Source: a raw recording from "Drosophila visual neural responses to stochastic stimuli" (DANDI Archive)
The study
The authors image neurons of the motion-detection circuit in the optic lobe of living fruit flies viewing visual stimuli. They alter ion channel expression in single cell types to ask how the timing of excitatory and inhibitory inputs relates to the speed tuning of motion detection.

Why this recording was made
It is one of many, including control flies and other manipulations, and was not chosen for what it shows. This female fly overexpresses the potassium channel slowpoke in Mi1, a medulla neuron that excites the T4 motion detectors. The single grey panel is two-photon fluorescence (930 nm) of GCaMP6f in Mi1, brighter when calcium rises. The clip runs 0 to 59.69 s in 195 frames, about 0.31 s apart, each averaging 4 raw frames, so fast changes are blurred. Times assume 13 Hz; the file's series header says 3 Hz, taken to be an error. Contrast is fixed, bleaching is uncorrected and the scale is not recorded. Stored frames appear already motion-corrected, which can leave black margins and jumps. Stimulus content and times are not stored; horizontal stripes or uniform flicker are probably stray stimulus light.

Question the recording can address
Does Mi1 fluorescence change during this minute, where and when, and can any change be separated from movement of the tissue or image?

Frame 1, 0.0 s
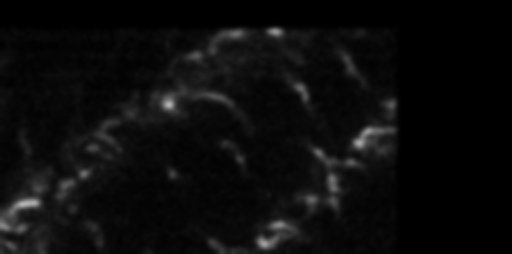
Mi1 neurons in the living fly's medulla carry brightness signals to the motion detectors, and this frame gives their starting state. Each visual column contains one Mi1, whose axon runs through the medulla with arbors at several depths. In other work, Mi1 depolarises to brightening because inhibition is relieved: L1's glutamate acts through GluClα, and GABA receptors are needed too (PMC6845231). Calcium then enters, and Mi1's terminals in layer M10, cholinergic by immunolabelling (PMC5435463), probably excite T4 dendrites. T4 compares this excitation with differently timed inputs, so Mi1's kinetics help set speed tuning. Slowpoke is a calcium-activated potassium channel; extra copies probably hasten repolarisation and shorten or shrink Mi1's response, though this fly alone, without a control, cannot show that.

GCaMP6f here outlines two bands of patchy arbors, one curving along the upper left and one along the lower right, joined in places by thin, curved neurite segments. These are probably arbors at different medulla depths with axons cut obliquely between them, but I cannot assign layers with confidence. One compact varicosity or neurite cross-section in the upper-left band stands out. Its brightness could reflect high calcium, more indicator or a process lying squarely in the plane, so a single frame establishes only a baseline, not activity.

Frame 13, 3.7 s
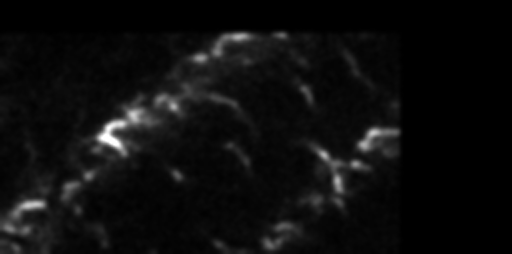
One Mi1 arbor in the upper-left band, probably belonging to a single column, has taken up calcium far more than its neighbours. Its hooked branch was already faintly outlined at the start, brightens at about 1.8 s, is intense by 2.5 s and is still about five times its starting level at 3.7 s, while the patch just beside it along the band rises later and less. Most other arbors share a smaller rise that peaks near 2.2 s, less than twofold above their start, and then ease while the hook holds. Because the hook keeps its shape, a local calcium rise explains its excess better than tissue drift; the shared part could be focus or light level.

The likely cause is brightening at that column's point in visual space, relieving inhibition so that Mi1 depolarises and voltage-gated calcium channels open. The more than one second of elevation may reflect lasting input: in other flies Mi1 calcium settles to a plateau during a 5 s flash (PMC6845231). Slow calcium and indicator clearance is the alternative, so it says little about slowpoke. The early bright varicosity's fading, with separate spots appearing beside it at 3.7 s, could be a focus change.

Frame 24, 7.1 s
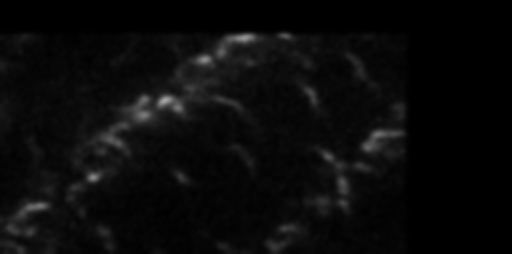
The calcium rise in the hook-shaped Mi1 arbor ends here, after about four seconds, while an arch-shaped arbor further along the same band has a rise of its own. The arch first shows at 3.7 s, more than doubles in brightness by 5.5 s and is still strong at 6.8 s. The hook is intense at 5.5 s, weakens through 5.8 and 6.5 s, and is near its starting level by 7.1 s, now dimmer than the arch. A compact spot higher along the band also brightens about twofold by 5.5 s, whereas the elbow-shaped arbor of the lower-right band changes little. That staggered order favours calcium rising and falling in different columns at different times, although all arbors also dim by 7.1 s and a slight change in the hook's outline leaves room for a focus shift.

Probably this column's excitatory drive waned, its calcium channels closed and pumps cleared the calcium. GCaMP6f usually decays within several hundred milliseconds, so the slower fall may reflect gradually declining input; slowpoke's contribution cannot be separated without a control.

The dip at 4.3 s and peak at 5.5 s involve both bands and the thin neurites, so a focus or light-level change could produce them as readily as shared visual drive.

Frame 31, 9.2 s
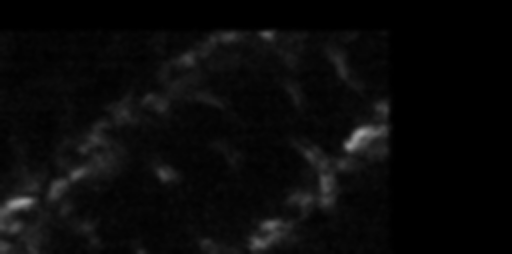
An elbow-shaped Mi1 arbor at the outer end of the lower-right band probably regains calcium here, just before much of the upper-left band goes dim. It had been as bright near 2 and 6 s and dimmed to less than half by 7.4 s. At 8.0 s it brightens along with nearly every arbor and neurite, a shared rise that focus could explain. By 8.6 s most others have slipped back while the elbow, its shape still intact, stays bright, especially at its tip. That divergence hints at local excitation in one column, but the level lies within this arbor's earlier range, so the evidence is modest.

From 8.9 s thin neurites blur, the elbow becomes a broader diagonal and most of the upper-left band dims. The image edge steps sideways with the tissue, so the blur at 8.9 s partly comes from averaging across a registration step; outlines remain altered at 9.2 s, however, so the plane has probably shifted as well. The faint stray light in the background also changes from flicker to fine stripes at about this time, so weaker visual drive may add to the dimming. The elbow's persistent brightness therefore cannot time its calcium decay, and the compact process between the bands looks broader without clear evidence of activity.

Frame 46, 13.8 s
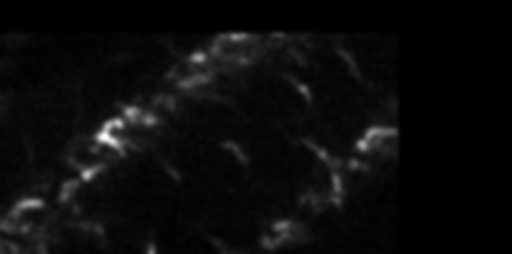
The hook-shaped Mi1 arbor in the upper-left band probably takes up calcium a second time, once the tissue has partly settled. Its branches sharpen between 9.8 and 12.3 s as the blur recedes, a recovery that needs no calcium change. Between 12.9 and 13.8 s the already resolved hook brightens strongly without changing shape, its two neighbours along the band rise less, and the lower-right arbors stay level or dim slightly. That regional pattern favours renewed visual drive to this column and those nearby, again probably through relief from L1 inhibition.

Focus is a real competitor, because the compact process between the bands fades while a curved neurite beside it and another further out become clearer, as if the plane were shifting. Such a shift probably adds to the rise. The elbow remains bright through 12.9 s, then eases; whether its calcium is falling is unclear. A repeat in the same arbor suggests Mi1 stays excitable despite extra slowpoke, but says nothing about its kinetics.

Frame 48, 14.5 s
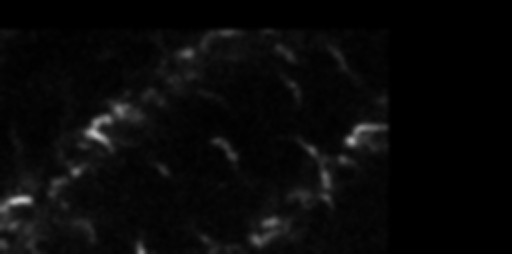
The hook-shaped Mi1 arbor dims within one frame here, too briefly to show that its second response is ending. It stays intense at 14.2 s, then loses about a third of its brightness by 14.5 s, along with its neighbours along the band. Falling drive and calcium clearance could do this, since GCaMP6f can decay appreciably in a few hundred milliseconds. The faint stray light has been flickering since about 13.2 s, so a brief darkening of the stimulus could have reached several columns at once.

Focus is a weaker rival than the picture first suggests. The sideways jump carries the image edge with it, so it is probably a registration step, and the hook's outline matches the previous frame as closely as consecutive frames usually do, although the paired spots beside it look hazier.

An arc-shaped arbor at the lower end of the upper-left band brightens as the hook's stretch dims, and the elbow does so too, so the change is not a uniform loss of light. The arc has been as bright before, near 2 and 6 s, so this is a fluctuation in an arbor already visible rather than evidence of a newly excited column.

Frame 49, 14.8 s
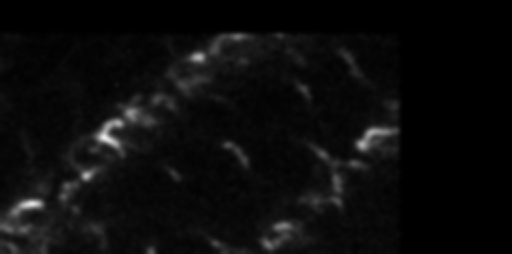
The hook-shaped Mi1 arbor probably keeps its calcium raised, because the dip at 14.5 s partly reverses within one frame. The hook regains about half of the lost brightness, the varicosities along the upper-left band recover too, and the registration step largely reverses. Outlines barely change across the dip and recovery, so a focal excursion is not required. A full loss and renewed entry of calcium would be quick even for GCaMP6f; a partial fall during a short darkening within a flickering stimulus, or a change in light level, is more plausible.

The arc-shaped arbor at the lower end of the band behaves differently. It brightened while the hook's stretch dimmed and grows slightly brighter now, so it does not simply mirror its neighbours. That allows calcium entry in another column, probably through visual drive, but it only returns to levels it reached near 2 and 6 s. Slowpoke's effect on kinetics remains unreadable here.

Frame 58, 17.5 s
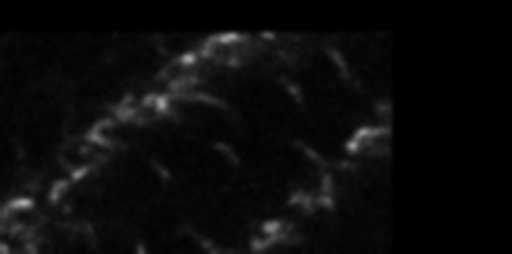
The hook-shaped Mi1 arbor's second calcium rise probably ends here, while the arch-shaped arbor two patches further along the upper-left band becomes active again. After a brief dimming of nearly all arbors at 15.4 s, the hook is intense again at 15.7 s, so that dip was more likely a focal excursion or light change than calcium leaving and returning. The hook then fades through 16.0 to 16.6 s with its shape intact, while the band's compact varicosity and the elbow are bright at 16.6 s. That divergence favours waning drive and calcium clearance in this column.

The arch brightens at 15.7 s and holds through 16.6 s, suggesting that excitation is now stronger in a nearby column. A thin neurite beside it appears at the same time, either sharing the calcium or entering the plane. Neurites look doubled at 16.9 s and blurred at 17.2 s as the image edge steps, so averaging across a registration jump accounts for that without movement of the brain. The arch's changed outline at 17.5 s does suggest a shift in plane, so its later concentrated brightness cannot be read as calcium alone, nor the hook's fall assigned to slowpoke.

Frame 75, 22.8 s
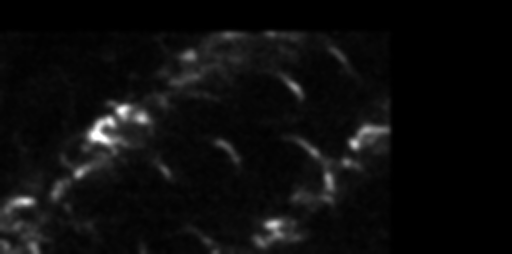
The hook-shaped Mi1 arbor takes up calcium a third time, more intensely than at the start of this interval and together with the paired varicosities beside it. Both are faint but already resolved at 20.9 s, bright by 21.8 s and brighter still at 22.8 s with their shapes largely kept, while the lower-right arbors change much less. That local rise favours renewed excitation of this column and probably its neighbour, plausibly through relief from L1 inhibition. Extra slowpoke has therefore not abolished these repeated rises, though their size relative to normal is unknown.

The compact process further along the band, with its attached neurite, is bright at 17.8 and 20.3 s and has lost more than half of that brightness by 21.5 s, before the hook's main rise. That order fits waning drive to a separate column better than inhibition spreading from the hook's column, but several thin neurites between the bands brighten soon after, so a depth shift probably contributes. The near-global dimming and blur at 19.4 s, partly reversed by 20.3 s, follow the stray light's change from flicker to stripes near 18.5 s, so weaker shared drive may contribute alongside movement.

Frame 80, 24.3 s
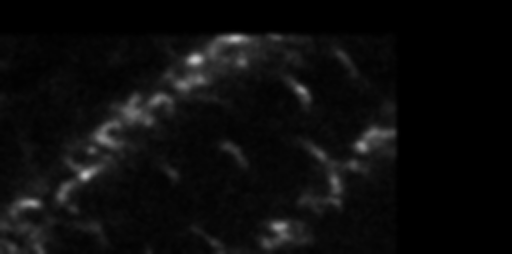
The hook-shaped Mi1 arbor and its paired varicosities probably lose calcium here, but tissue movement overtakes the decline. Both stay intense to 23.1 s and clearly weaken by 23.4 s with their shapes intact, while some thin neurites change little, which fits fading excitation and calcium clearance in these columns. The elbow dims at the same step, so focus or light level may contribute.

At 23.7 s nearly every arbor softens, and by 24.0 s the paired varicosities give way to a hazy patch as the arch and compact varicosity further along the band emerge. This points to a different tissue depth, so the later drop in the hook cannot time its decay or reveal slowpoke's effect.

The compact varicosity faded as the hook rose and now returns as it falls, with the arch, much as near 16 s. That pairing makes focus a stronger rival to my earlier reading of the arch as a newly excited column, although alternating visual drive remains possible.

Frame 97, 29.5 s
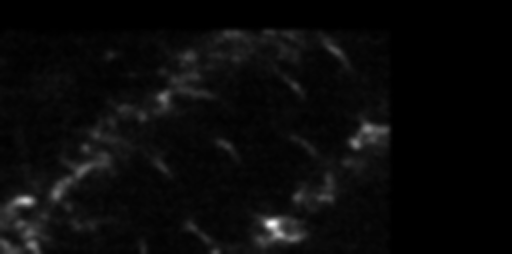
Mi1 arbors further along the upper-left band than the hook probably have a brief calcium rise here, before a different arbor in the lower-right band becomes the brightest. After the blur of 25.2 s, the compact varicosity and the two-lobed arbor beside it sharpen by 26.2 s, are intense at 27.1 s and lose much of that brightness over the next second. The two-lobed arbor doubles and halves again with its outline kept and the elbow stays nearly level, favouring local excitation, although thin neurites partly share the rise and fall, so focus or light level contributes.

By 29.5 s the two-lobed arbor is back at its resting level. The compact varicosity recovers partly at 28.6 to 28.9 s and is still visible, so the two are probably driven separately. The stray light changes from flicker to stripes near 28.6 s, which may have removed what drive remained to the two-lobed arbor. The lower-right arbor nearest the lower edge has climbed steadily since about 26.5 s and is intense; lasting drive could do this, but its altered outline suggests a changing plane too. The earlier arch shrinks to a wedge, strengthening focus as the explanation for its appearance. Slowpoke's effect on calcium timing remains unresolved.

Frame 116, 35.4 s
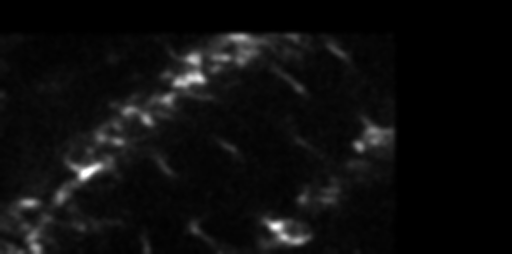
The hook-shaped Mi1 arbor and its paired varicosities probably take up calcium a fourth time, then excitation shifts to columns on either side of them. They start to brighten at 31.4 s even though nearly every other arbor dims, which a light-level change cannot explain. By 32.6 s they are intense; they then weaken through 33.5 to 34.5 s with their outlines kept, fitting waning drive and calcium clearance. The compact varicosity fades by 31.4 s, before their main rise, and brightens at 33.2 s while they are still bright, so the two states are not strictly exclusive, as a simple focus switch would predict.

At 35.4 s the two-lobed arbor further along, the upper end of the band and a forked arbor below the hook light up, all already resolved at 34.5 s. The stray light returned to flicker at about 33.8 s, so the stimulus has probably changed, and the lower-right arbors end close to their 34.5 s level, favouring regional visual drive. Some neurites lengthen or reappear, so a depth shift contributes. Mi1's responses remain repeatable, but slowpoke's effect on their timing stays unreadable.

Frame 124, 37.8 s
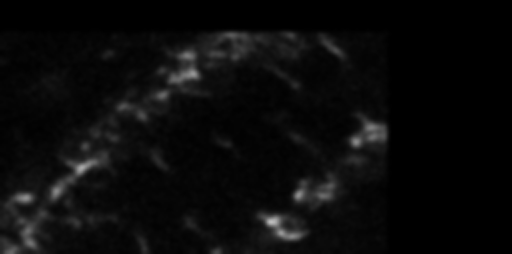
Mi1 arbors in the upper-left band probably lose calcium over these two seconds, while a swing in tissue depth disturbs both bands. The two-lobed arbor and the upper end of the band peak at 35.7 s and the forked arbor stays bright to 36.3 s; by 37.8 s all three have fallen to about half or less. Outlines have by then returned close to those of 35.4 s, so the net loss favours waning drive and calcium clearance.

Between 36.3 and 36.6 s shapes change across both bands within one frame. The loop near the lower edge goes back to an outline it had about ten seconds earlier, and nearby varicosities merge, before most outlines return by 37.8 s. Tissue moving through the focal plane explains this, so the two-lobed arbor's dip and partial recovery at 37.5 s are probably focal. The arbor between the elbow and the loop brightens by 36.3 s, fades with the swing and brightens again as it reverses. It ends brighter than at 35.4 s with a similar outline, so calcium entry there is possible, but depth is at least as likely. The elbow ends where it began. The decay is too disturbed to reveal slowpoke's effect.

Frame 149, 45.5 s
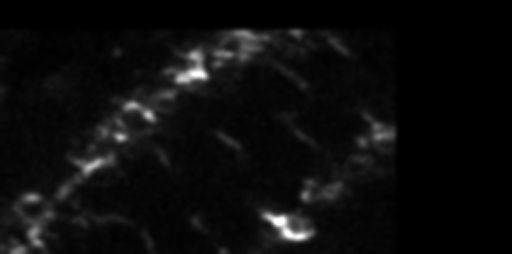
Two Mi1 arbors, the loop near the lower edge and the two-lobed arbor of the upper-left band, hold raised signal at the end of this interval, and their different time courses suggest separate columns. The loop nearly doubles between 40.3 and 41.2 s and then climbs slowly to 45.5 s with its outline kept. Its outline changed during that step, to one it also had at 36.0 s when it was dimmer, so a depth shift contributes but may not be the whole cause. Its neighbour toward the elbow peaks near 38.5 s and fades, and the elbow weakens, which argues against a common light-level change.

In the upper-left band, the compact varicosity and its attached neurite brighten from 38.5 s, are brightest near 40 and 42 s and are faint at 44.3 s. The two-lobed arbor stays dim from 39.7 to 41.5 s while that varicosity is bright, longer than the blur at 40.3 s can explain. It brightens briefly at 42.2 to 42.5 s and becomes intense at 44.3 s, as the stray light changes from stripes to flicker, and the hook rises modestly at 45.5 s. Excitation may have passed between columns as the stimulus changed, although some thin neurites sharpen while others fade. Slowpoke's effect on kinetics remains unreadable.

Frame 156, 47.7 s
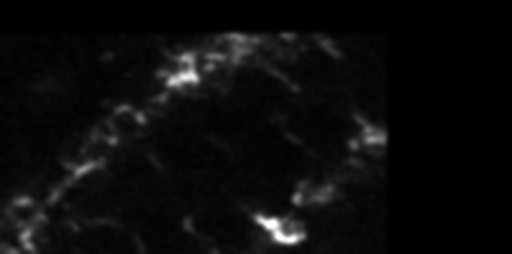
Two Mi1 arbors, the two-lobed one in the upper-left band and the loop near the lower edge, keep their raised signal, which probably reflects lasting excitation, though drift may add to the loop's. After a softening of most arbors at 46.2 s, the two-lobed arbor is brighter at 46.8 and 47.1 s than at 45.5 s with its outline kept, while the curved arbor midway along the band only returns to about its earlier level. That difference allows a modest further calcium entry, although a thin neurite near the two-lobed arbor also sharpens, so focus probably contributes.

At 47.4 s neurites appear doubled because one averaged frame spans a registration step: the image edge jumps by the same amount, so the brain need not have moved sideways. By 47.7 s outlines return, but the mid-band arbors and the two-lobed arbor are dimmer, one neurite between the bands has nearly vanished and another has become clearer. A slightly changed depth explains this as well as calcium clearance does, so the decline cannot reveal slowpoke's effect; the loop's persistence simply argues against a uniform loss of light.

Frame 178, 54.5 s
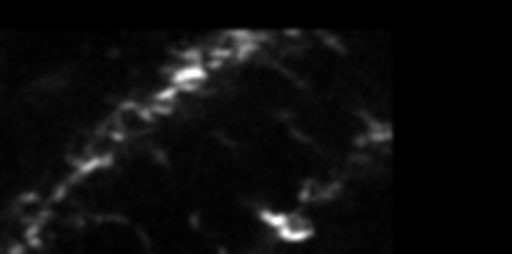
The two-lobed Mi1 arbor in the upper-left band loses its calcium and probably takes it up again about six seconds later, while the loop near the lower edge stays bright. The two-lobed arbor falls smoothly from 47.7 to 49.8 s with its outline largely kept, its excess halving in about half a second, and the compact spot above it falls as steeply. The loop holds and other outlines change little, so waning drive and calcium clearance explain this better than depth. The fall spans the moment, near 48.6 s, when the stray light changes from flicker to stripes, as expected if these columns had been driven by the flickering stimulus.

Most of the upper-left band brightens together at 51.1 to 51.4 s, the branch further down most strongly and the two-lobed arbor weakly, then fades within about a second, apart from the small varicosity beside the two-lobed arbor, which peaks again at 52.3 s. From 53.8 to 54.5 s, as the flicker returns, the two-lobed arbor becomes intense and the varicosity recovers while the elbow stays level. Renewed local excitation is likely, but the two lobes now look fused and a nearby neurite has blurred, so a depth shift contributes. The decay mixes input, clearance and GCaMP6f kinetics; slowpoke's effect remains unreadable.

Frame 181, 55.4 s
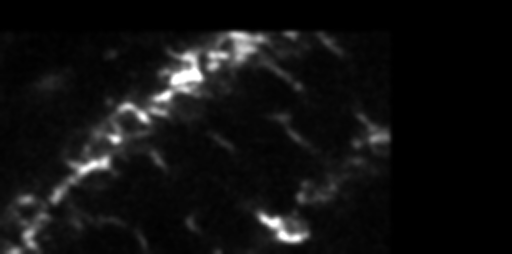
Mi1 arbors along the upper-left band probably gain calcium together here, as the tissue settles from its recent movement. The two-lobed arbor stays intense and the branch rising from it brightens from 54.8 s. The curved arbor midway along the band and the compact spot below it change little at first, then brighten clearly between 55.1 and 55.4 s with their outlines kept. The loop near the lower edge and the elbow stay roughly level, and the faint arbor between them dims slightly. This regional split fits visual drive spreading to several neighbouring columns better than a common light-level change.

Focus contributes, however, because several thin neurites between the bands sharpen over the same frames, so some of the gain is simply signal gathered back into narrower processes. The two-lobed arbor stays bright while its surroundings sharpen, which supports the renewed calcium rise I proposed, although its core is too bright on this display to show further increase.

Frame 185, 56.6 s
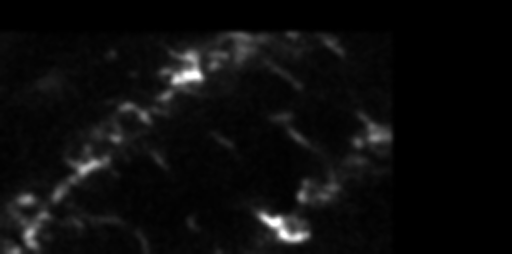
Mi1 arbors along much of the upper-left band lose the calcium they probably gained together just before, in one of the least disturbed declines so far. The curved mid-band arbor, the compact spot below it and the small varicosity beside the two-lobed arbor dim progressively from 55.4 to 56.6 s with their outlines kept. The varicosity falls most steeply by 56.0 s. Waning drive, perhaps from local darkening that restores L1's inhibition, would close calcium channels and let pumps clear the calcium. The decline of about a second still mixes input, clearance and GCaMP6f kinetics, so slowpoke's share stays hidden.

The loop near the lower edge stays bright, and the arbor between it and the elbow brightens by 56.6 s, arguing against a common loss of light. The two-lobed core also looks sustained, though display saturation could hide a partial fall. A slight tilt probably contributes: neurites near the upper-left band fade while one nearer the elbow becomes clearer.

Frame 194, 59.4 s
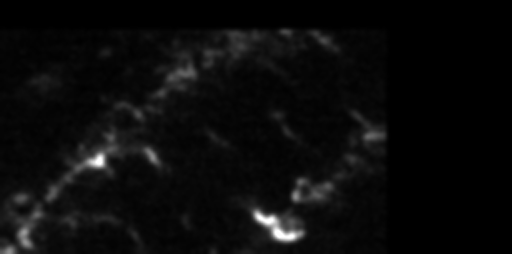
The two-lobed Mi1 arbor and its neighbours along the upper part of the band probably lose calcium together as the recording ends, while a branch further down the band stays more active. The two-lobed arbor holds through 58.5 s, so little fall was hidden at 56.6 s; it then drops to about a third by 59.4 s with its outline largely kept. The compact spot and the upper end of the band fall in similar proportion, and the elbow and several neurites dim too, but the loop stays intense and outlines hardly change. The stray light turns from flicker to stripes at about 58.8 s, just as this fall proceeds, so loss of visual drive across several columns, followed by calcium clearance, is the likeliest cause.

The branch is brightest at 58.2 s, together with a thin neurite beside it, and both keep most of that brightness to 59.4 s. A faint curved process now appears to join them, so they may belong to one excited Mi1; the branch's narrowing to a wedge, however, suggests the plane also shifted.

Across this minute Mi1 shows probable local, repeated calcium changes, but movement and the absence of a control leave slowpoke's effect on their timing unresolved.

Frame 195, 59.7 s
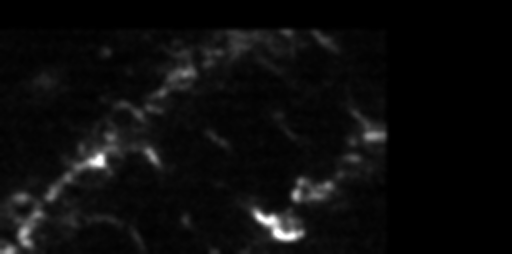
Mi1 shows no clear new calcium event in this final step. The arbor between the elbow and the loop, its small neighbours along the lower-right band and the elbow all brighten slightly. They also resolve into tighter spots, while a thin neurite between the bands fades. A small depth shift or reduced motion blur explains that mixture at least as well as calcium entering several columns together, and one frame is no larger than the usual flicker.

The two-lobed arbor stays dim while its outline sharpens a little, which supports the calcium loss I proposed at 59.4 s over simple defocus. The loop and the branch further down the upper-left band remain intense, consistent with lasting drive or high resting signal. The faint process between that branch and the nearby neurite is now weaker, so their belonging to one Mi1 remains a guess. Nothing here changes the overall reading or reveals slowpoke's effect.

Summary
Each Mi1 neuron serves one visual column. In other work, brightening relieves inhibition, through L1's glutamate and also GABA receptors (PMC6845231), so Mi1 depolarises, calcium enters, and its terminals probably excite T4. Slowpoke channels open with depolarisation and calcium and help repolarise the cell.

Here, individual Mi1 arbors probably gained and lost calcium at different times. A hook-shaped arbor in the upper-left band brightened at about 2–6, 13–16, 22–24 and 32–34 s. The two-lobed arbor further along rose near 27 and 35 s, briefly at 42.5 s, from 44 to 48 s and from 54 to 58.5 s, then dropped by 59.4 s. In the lower-right band, the loop climbed from about 26 s, stepped up near 40.5 s and stayed intense to the end. Local luminance changes are the likely cause, but the stimulus content is unknown.

The plane also drifted: outlines in both bands changed gradually through the minute, with a swing near 36.5 s, so the hook's identity late on is less secure. The sideways jumps carry the image edge with them and are registration steps; the doubled neurites at 16.9 and 47.4 s come from these steps.

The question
The movie answers largely yes. Mi1 fluorescence clearly changes, most strongly in the hook, the two-lobed arbor and the loop, at the times above. Calcium is the best explanation where arbors change with outlines kept while others do not: the hook at 2.5–3.7 and 12.9–13.8 s, and the upper band's falls at 47.7–49.8 and 58.5–59.4 s. In both falls the two-lobed arbor's excess decayed with a time constant of about 0.65 s, which mixes falling input, calcium clearance and GCaMP6f. Changes with altered outlines, as at 8.9, 24.0 and 36.6 s, cannot be separated from depth. The loop's gain follows the drift closely, so drift probably explains much of it. Without a matched control response, slowpoke's effect stays unknown.

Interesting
First, faint stray light alternates between flicker and fine stripes about every 5 s, a 10 s cycle also present in two control flies and another slowpoke fly. Mi1 follows it here: after 24 s the two-lobed arbor is on average more than twice as bright during flicker as during stripes, rising near 34, 44 and 54 s and falling as the flicker ends near 48.6 and 58.8 s. The hook's rises at about 2, 22 and 32 s come earlier in the cycle. A repeating stimulus reaching columns at different times probably does this. I am confident of the cycle, less of what was shown; aligning traces with the stimulus record, and imaging in darkness, would test it.

Second, the loop stayed bright for about 18 s while other arbors fluctuated. Drift into a brighter part of the arbor, sustained drive, high resting calcium or more indicator could do this. I am sure of the persistence, not its cause. A calcium-insensitive red marker in Mi1, with flashes of different durations, would distinguish these.

Third, the compact varicosity faded before the hook's rises near 22 and 32 s, and both were bright at 33.5 s. That order is against inhibition spreading from the hook's column; separately timed drive or shifting focus fits better. Confidence is low; fast volumetric imaging with centre and surround flashes would separate them.

